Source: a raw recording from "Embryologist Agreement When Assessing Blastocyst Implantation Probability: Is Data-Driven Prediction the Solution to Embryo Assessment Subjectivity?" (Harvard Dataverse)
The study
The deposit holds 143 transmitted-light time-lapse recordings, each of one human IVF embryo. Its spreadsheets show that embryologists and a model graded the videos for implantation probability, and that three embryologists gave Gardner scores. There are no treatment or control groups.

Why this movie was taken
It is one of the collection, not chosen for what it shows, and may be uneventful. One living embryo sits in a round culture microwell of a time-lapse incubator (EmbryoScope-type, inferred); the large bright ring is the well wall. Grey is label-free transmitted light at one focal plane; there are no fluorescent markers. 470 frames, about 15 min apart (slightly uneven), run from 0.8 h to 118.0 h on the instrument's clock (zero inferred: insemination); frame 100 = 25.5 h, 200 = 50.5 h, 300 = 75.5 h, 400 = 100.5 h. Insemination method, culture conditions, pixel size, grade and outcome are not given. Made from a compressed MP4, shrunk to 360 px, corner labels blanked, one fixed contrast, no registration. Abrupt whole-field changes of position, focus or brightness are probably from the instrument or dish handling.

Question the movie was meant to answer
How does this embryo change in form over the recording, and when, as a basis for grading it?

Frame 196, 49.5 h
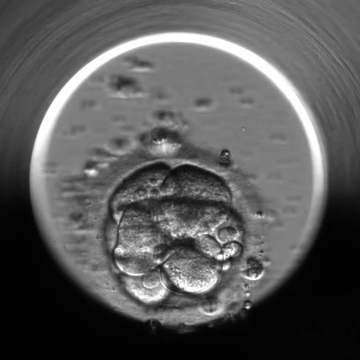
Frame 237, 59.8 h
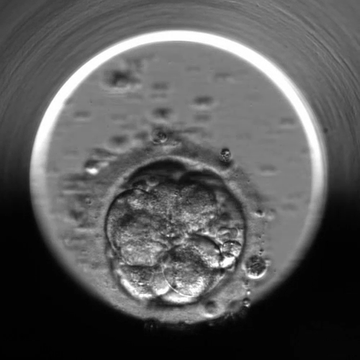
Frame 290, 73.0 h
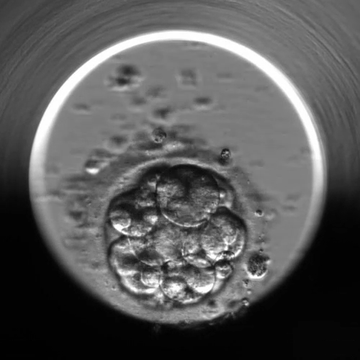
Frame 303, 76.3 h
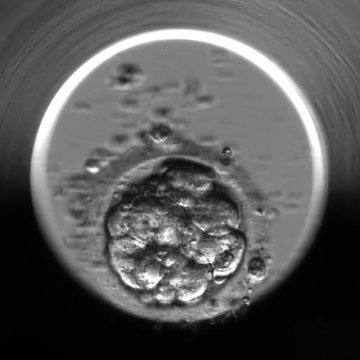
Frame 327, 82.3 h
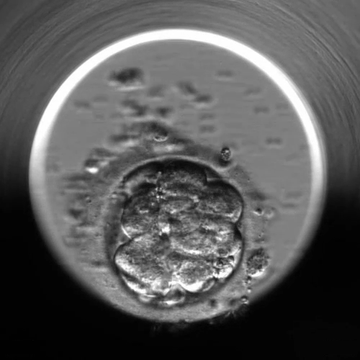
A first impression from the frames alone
The body excluded at compaction may descend from a pale compartment visible a day earlier. At 49.5-57.5 h the upper-left blastomere is pale and holds small rounded bodies, and a pale crescent with similar bodies persists there at 61.0-67.8 h. Bubble-like bodies are conspicuous in that region at 76.3-77.8 h, and from about 79.3 h a flattened compartment lies outside the compacting mass at the same site. Continuity across these stages is inference, since the region is crowded at 71-77 h. If true, exclusion could be foreshadowed near the 8-cell stage by a multinucleated, vacuolated or organelle-poor cell.

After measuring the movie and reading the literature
Origin of an embryo's left-out body stays unproven
In this one human embryo a clear cell holding small round bodies sits at the upper left a day before a similar body is left outside the compacting ball of cells, but the clear cell first pulls away and leaves the spot empty for at least two hours, so this movie cannot show that they are the same.

The test this finding needs, an unbroken trace from the pale cell to the excluded body, failed here and in the three other movies opened (0 of 4). Multi-plane images, a DNA marker and genetics are not available.

Both ends of the first reader's story are real. In the 8-cell-stage embryo an upper-left cell carries three clear round bodies from 49.5 h, about two hours after it formed, and at least one remains near 59 h. They may be several nuclei, micronuclei or vacuoles. A pale cap stays against the zona there until about 68 h. At 80-94 h a flattened body lies outside the compacted mass in the same region.

The middle is not as described. I registered the frames, unwrapped the embryo and measured how far its outer edge reached in each direction. Where the cap had touched the zona (240-248 degrees), the edge fell from 83.5 px to 71-74 px at 76.2-78.0 h and returned by 78.8 h; the next sector to the left was vacated for about ten hours. A control sector stayed at 77-83.5 px. Bubbles visible during the gap are on the neighbouring mass's exposed surface, not inside a pale compartment. The later body then appears at the left flank of a granular cell that had moved in at about 76.5 h. It is smooth and vesicle-free, and spreads leftward along the zona over roughly two hours.

The cap may have been hidden behind that cell and pushed out again: its last visible position adjoins the point of emergence. I put this slightly under even odds. Almost as likely is a different cell coming from outside the plane; a pale sliver sat above the round cell just before. Pooled fragments are unlikely as the main source. Drift, repeated frames and brightness do not explain the gap, but a single focal plane can make a persisting cell seem to vanish.

Forecasting exclusion from pallor is not supported. Paleness is partly shading, as texture overlapped with the granular top cell; other material is excluded elsewhere; XSBL_830 put out granular lobes with no pale precursor in sampled frames.

The record does not mention this, and the source paper could not be read. Exclusion is common: about 30% of morulae in one series showed exclusion alone, with more chaotic division but no more multinucleation. The nearest paper already followed excluded cells from abnormal mitoses and found genome loss; non-dividing early blastomeres are also reported as later excluded. What remains is one incompletely traced case.

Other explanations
1. The lobe is another cell, or an outgrowth or daughter related to the top granular cell, arriving from outside the focal plane. FOR: it emerges at that cell's left flank after the cell's arrival at frames 303-305; a pale sliver already lay above the round cell in frames 301-302. AGAINST: the boundary line between lobe and cell rules out a simple outgrowth, though a daughter or neighbour would also show one. About 40%, not separable from the leading reading.
2. The body is pooled fragments or bubbles from the surface seen at frames 297-310. FOR: bubbles are at the site and granules gather at the lobe's inner corner at frames 328-336. AGAINST: the lobe begins smooth and vesicle-free, from the right, with the bubbles below it. About 10% as main source; mixing is likely.
3. Focus or drift artefact as the whole explanation. Drift is at most about 3 px against edge changes of about 10 px, and the control sector stays at 77-83.5 px. About 5%; a single focal plane could still have hidden the cap.
Nature of the bodies: nuclei or micronuclei against vacuoles or inclusions cannot be decided. Appearance about 2 h after division favours re-formed nuclei (inference).

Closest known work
NEAREST, PMC5575028 (opened, passages): human time-lapse; in some embryos cells excluded at the blastocyst stage were linked to abnormal later-cleavage mitoses and followed, failed to join at compaction, and excluded cells showed genome loss. Same kind of link, with genetics; the present movie has neither secure tracing nor genetics. What is left as new: only this individual, incompletely traced case.
PMC9883889 (opened, passages): 281 human morulae; 54.4% partial compaction, 29.5% exclusion only. Irregular chaotic division is associated with partial compaction and highest with exclusion (22.9% against 7.8% full); multinucleation shows no difference (52.3% full, 45.8% excluded). This speaks against a multinucleation forecast, though it is scored per embryo rather than per cell.
PMC10875028 (opened, passages): review; cites Daughtry 2019 for non-dividing early-cleavage blastomeres that are later excluded, chaotic in chromosome number, with abnormal nuclei. In that text exclusion is into the blastocoel; here the body is under the zona.
PMC6396419 (Daughtry 2019): tried, not in the open collection.
PMC7539487 and PMC10310642: seen as search abstracts only; expelled debris compared genetically with the blastocyst.

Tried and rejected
A first polar unwrapping centred too low was discarded and redone. Texture as a measure of 'pale' did not separate the cell cleanly, against the pale-cell reading. Unbroken frame-by-frame tracing failed at frames 303-310. The lower-left pale cell as a within-embryo control was only partly traceable. The first cleavage looks disturbed (lobed cells and fragments at frames 90-106, two clear cells by 112-130), but its link to the later cell was not traced. Not run: blinded tracing, and frame-by-frame tracing of the other movies.

